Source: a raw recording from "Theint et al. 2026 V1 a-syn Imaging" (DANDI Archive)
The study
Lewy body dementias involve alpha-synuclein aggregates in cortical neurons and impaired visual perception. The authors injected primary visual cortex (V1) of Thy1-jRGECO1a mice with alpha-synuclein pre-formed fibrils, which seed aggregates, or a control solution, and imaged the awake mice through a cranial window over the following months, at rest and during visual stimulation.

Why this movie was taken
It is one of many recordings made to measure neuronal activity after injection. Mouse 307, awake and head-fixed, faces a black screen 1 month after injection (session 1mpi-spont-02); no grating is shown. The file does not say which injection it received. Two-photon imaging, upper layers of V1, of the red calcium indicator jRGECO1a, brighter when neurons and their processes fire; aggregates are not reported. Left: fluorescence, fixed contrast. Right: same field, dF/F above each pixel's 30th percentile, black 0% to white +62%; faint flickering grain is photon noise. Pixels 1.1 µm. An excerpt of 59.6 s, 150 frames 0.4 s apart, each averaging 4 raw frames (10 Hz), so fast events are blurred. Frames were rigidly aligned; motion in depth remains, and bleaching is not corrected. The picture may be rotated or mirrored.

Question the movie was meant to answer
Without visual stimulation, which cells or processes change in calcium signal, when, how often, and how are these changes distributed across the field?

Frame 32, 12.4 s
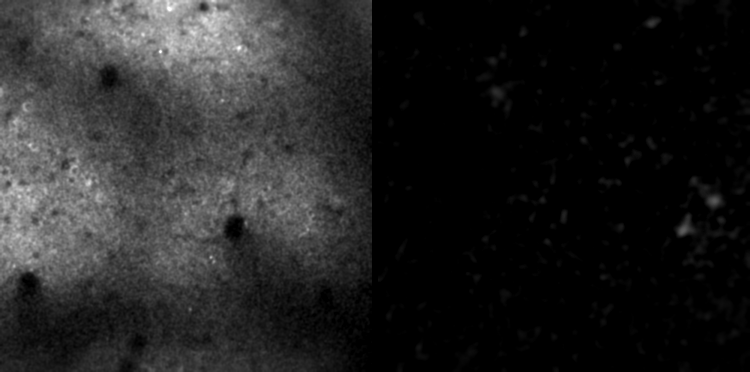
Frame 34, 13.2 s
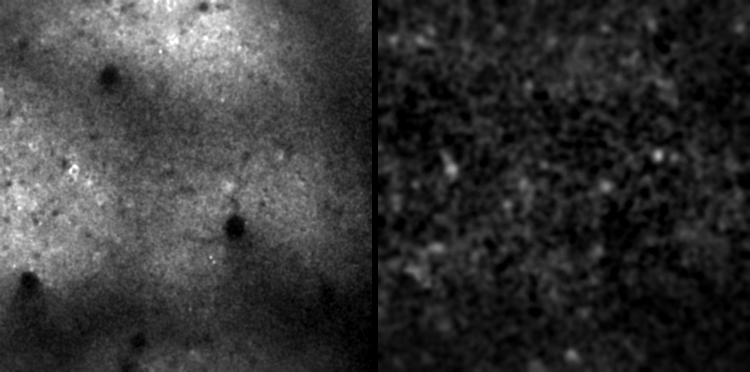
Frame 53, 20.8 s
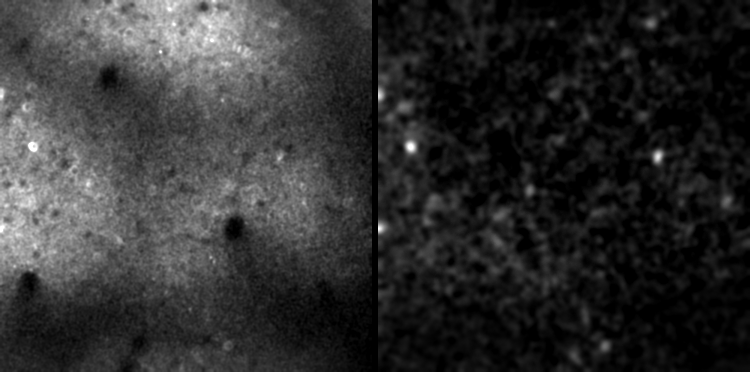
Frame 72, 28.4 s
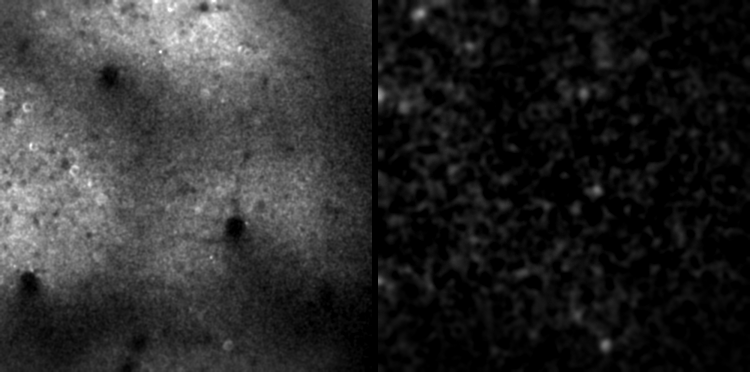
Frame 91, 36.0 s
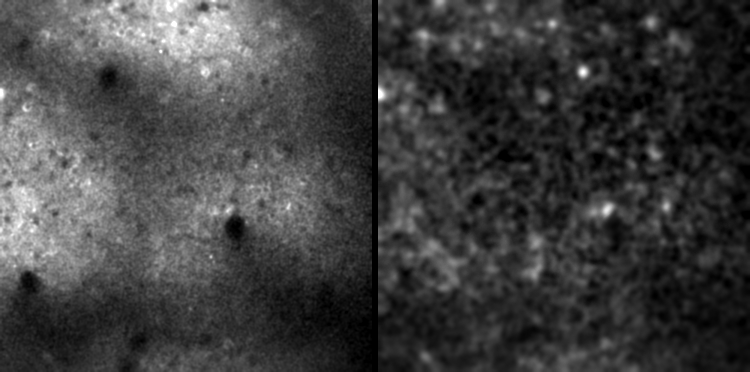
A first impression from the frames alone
A widely separated pair of neurons repeatedly bursts together, sometimes with a third cell. Seen in frames: the soma beyond the central vessel is up at 8.4, 10.0, 20.8, 35.6 and 53.6 s, and the border soma is up at all five times. At 13.2 s the vessel-side soma fires without it. At 20.8 and 35.6 s the lower-band ringed cell is up as well, and it is visible in raw fluorescence. At 10.0, 20.8 and 35.6 s most of the field is quiet, so a broad neuropil rise does not explain the match. Inference: shared input or membership of one distributed ensemble. The border soma is also active without its partner (34.0 s and after 53.6 s), so any link is partial. A small lateral shift could reveal the border soma, and about 100 active sites offer many chance pairs.

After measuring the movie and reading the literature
Distant visual-cortex neurons tend to fire together
In an awake mouse facing a black screen, a nerve cell at the edge of the picture brightened in five of the six strong events of a cell about 0.3 mm away, but 42 other distant pairs in the same minute were at least as well matched, so this looks like ordinary shared spontaneous activity.

What could not be tested comes first. The same cells could not be found in the two other recordings of this mouse, the alignment offsets applied before export are not available, and no behaviour was recorded in the file. Persistence and cause of the match are therefore open.

The first reader's observation holds. Three real cell bodies are visible in raw fluorescence: one cut by the left border (B), one beyond the central vessel (P, about 316 um away) and a ringed soma in the lower band (T, about 370 um from B). B is in its top tenth of frames at 5 of 6 strong P events and fails at 13.2 s. Two of the five rises are under 2 robust SD, and event-onset tests are weak (p 0.04 to 0.10). The continuous traces do better: B-P correlates at 0.47-0.49, above all 141 circular shifts, in each third of the clip and without the two large field events.

"A pair with an occasional third" is the wrong shape. B follows T more closely (0.54-0.58) than P, and P and T are only weakly linked (0.21-0.25).

Nor is the pair special. It ranks 43rd of 23,858 distant pairs and fails family-wise correction; 872 pairs exceed all of their own shifts, against 168 expected. The excess of strongly synchronous distant pairs (126 against 12) appears in all six movies, four other recordings at rest or with gratings from other mice and sessions included, while silent and dark non-firing sites give 0 to 2 such pairs. Those counts are of active sites, not proven separate neurons.

Could processing have made it? Lateral shift is unlikely: residual shifts are under half a pixel and other edge cells do not follow P. The right panel's baseline played no part, since traces come from the left panel. Averaging four raw frames widens "together" to 0.4 s, and a 60 s excerpt gives only six P events. Motion in depth is not excluded: image match dips near two events, and removing field-wide components cuts B-P to 0.20-0.43. I favour neural co-activity because those components look like cells and dark bodies do not co-vary, but this is inference.

Spatially distributed coactive groups in spontaneous awake mouse visual cortex are established with the same kind of test (PMC8376248). Pairwise synchrony was also measured in a fibril model in another area (PMC8643497). The source paper could not be opened, and the injection is unknown, so nothing here bears on alpha-synuclein. This is an ordinary example of a known kind of activity.

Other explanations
1. Chance selection, with no specific link between B and P (about 30%; overlaps the main account). For: found by eye, rank 43, fails family-wise correction, onset p 0.04-0.10. Against: above every shift and in all three thirds.
2. Lateral shift bringing the border soma into view (about 3%). Against: residual shifts at most 0.45 px; r of B with shift 0.02 and -0.23; columns 3-7 alone give r = 0.42; seven other left-edge sites give r with P of -0.07 to 0.27. The alignment offsets applied before export are not available, so the decisive regression could not be run.
3. Motion in depth (about 7%). For: template match dips around the frame 90 and 135 events; field-wide components correlate with B up to 0.64; regressing them gives B-P 0.20-0.31 with six components (circular p up to 0.043; ranks 211-835) and 0.32-0.43 with three. Against: the component maps are dominated by bright cell-like spots and follow the 90/135 events, so probably contain cell activity; sharpness r only 0.04-0.19; dropping both events leaves B-P 0.43 and B-T 0.49; dark bodies show no correlated pairs. Dark bodies are a partial control: focus could affect bright somata more. Not excluded.
4. Neuropil or photon noise (about 2%). Against: local annulus subtraction, field-mean regression, bodies visible in raw frames, silent sites near zero.
5. Fibril effect: cannot be tested; the injection is not given.

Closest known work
PMC8376248 (opened in passages), the nearest: layer 2/3 of awake mouse visual cortex; coactive pairs in spontaneous activity defined by circular-shift surrogates, grouped into ensembles, plotted at cell positions and tracked for weeks. Same: spontaneous co-activity of V1 cells and the same kind of test. Differs: GCaMP6, 5 min sessions, follow-up over days. Left as new: nothing beyond another instance with jRGECO1a.
PMC8643497 (opened in passages): pairwise calcium correlations against circularly shuffled data in somatosensory cortex after striatal fibrils; raised during whisking, not in stationary epochs. Differs: area, injection site, time point, group comparison.
PMC5519560 (search abstract only): neuropil noise correlations coherent across the mouse V1 surface.

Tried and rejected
Tests that could not be run: regression on the alignment offsets applied before export; full 10 Hz traces; the same cells in other sessions (registration failed); behaviour.
Edge-shift artefact: rejected on residual shifts, inner columns and other edge sites. Dependence on the two big field events: rejected. Removing field-wide components: lowered B-P to 0.20-0.43, B-T to 0.34-0.58, depending on the version; not accepted as proof of motion because the components contain cell activity. Detector control: 14 negative-going against 223 positive sites; 31 against 169 in rec_16236187. Lag: both pairs peak at zero at 0.4 s resolution, so no leader can be named. Silent sites show a small excess of pairs above all shifts (219 against 168 expected), so a weak field-wide signal remains there.

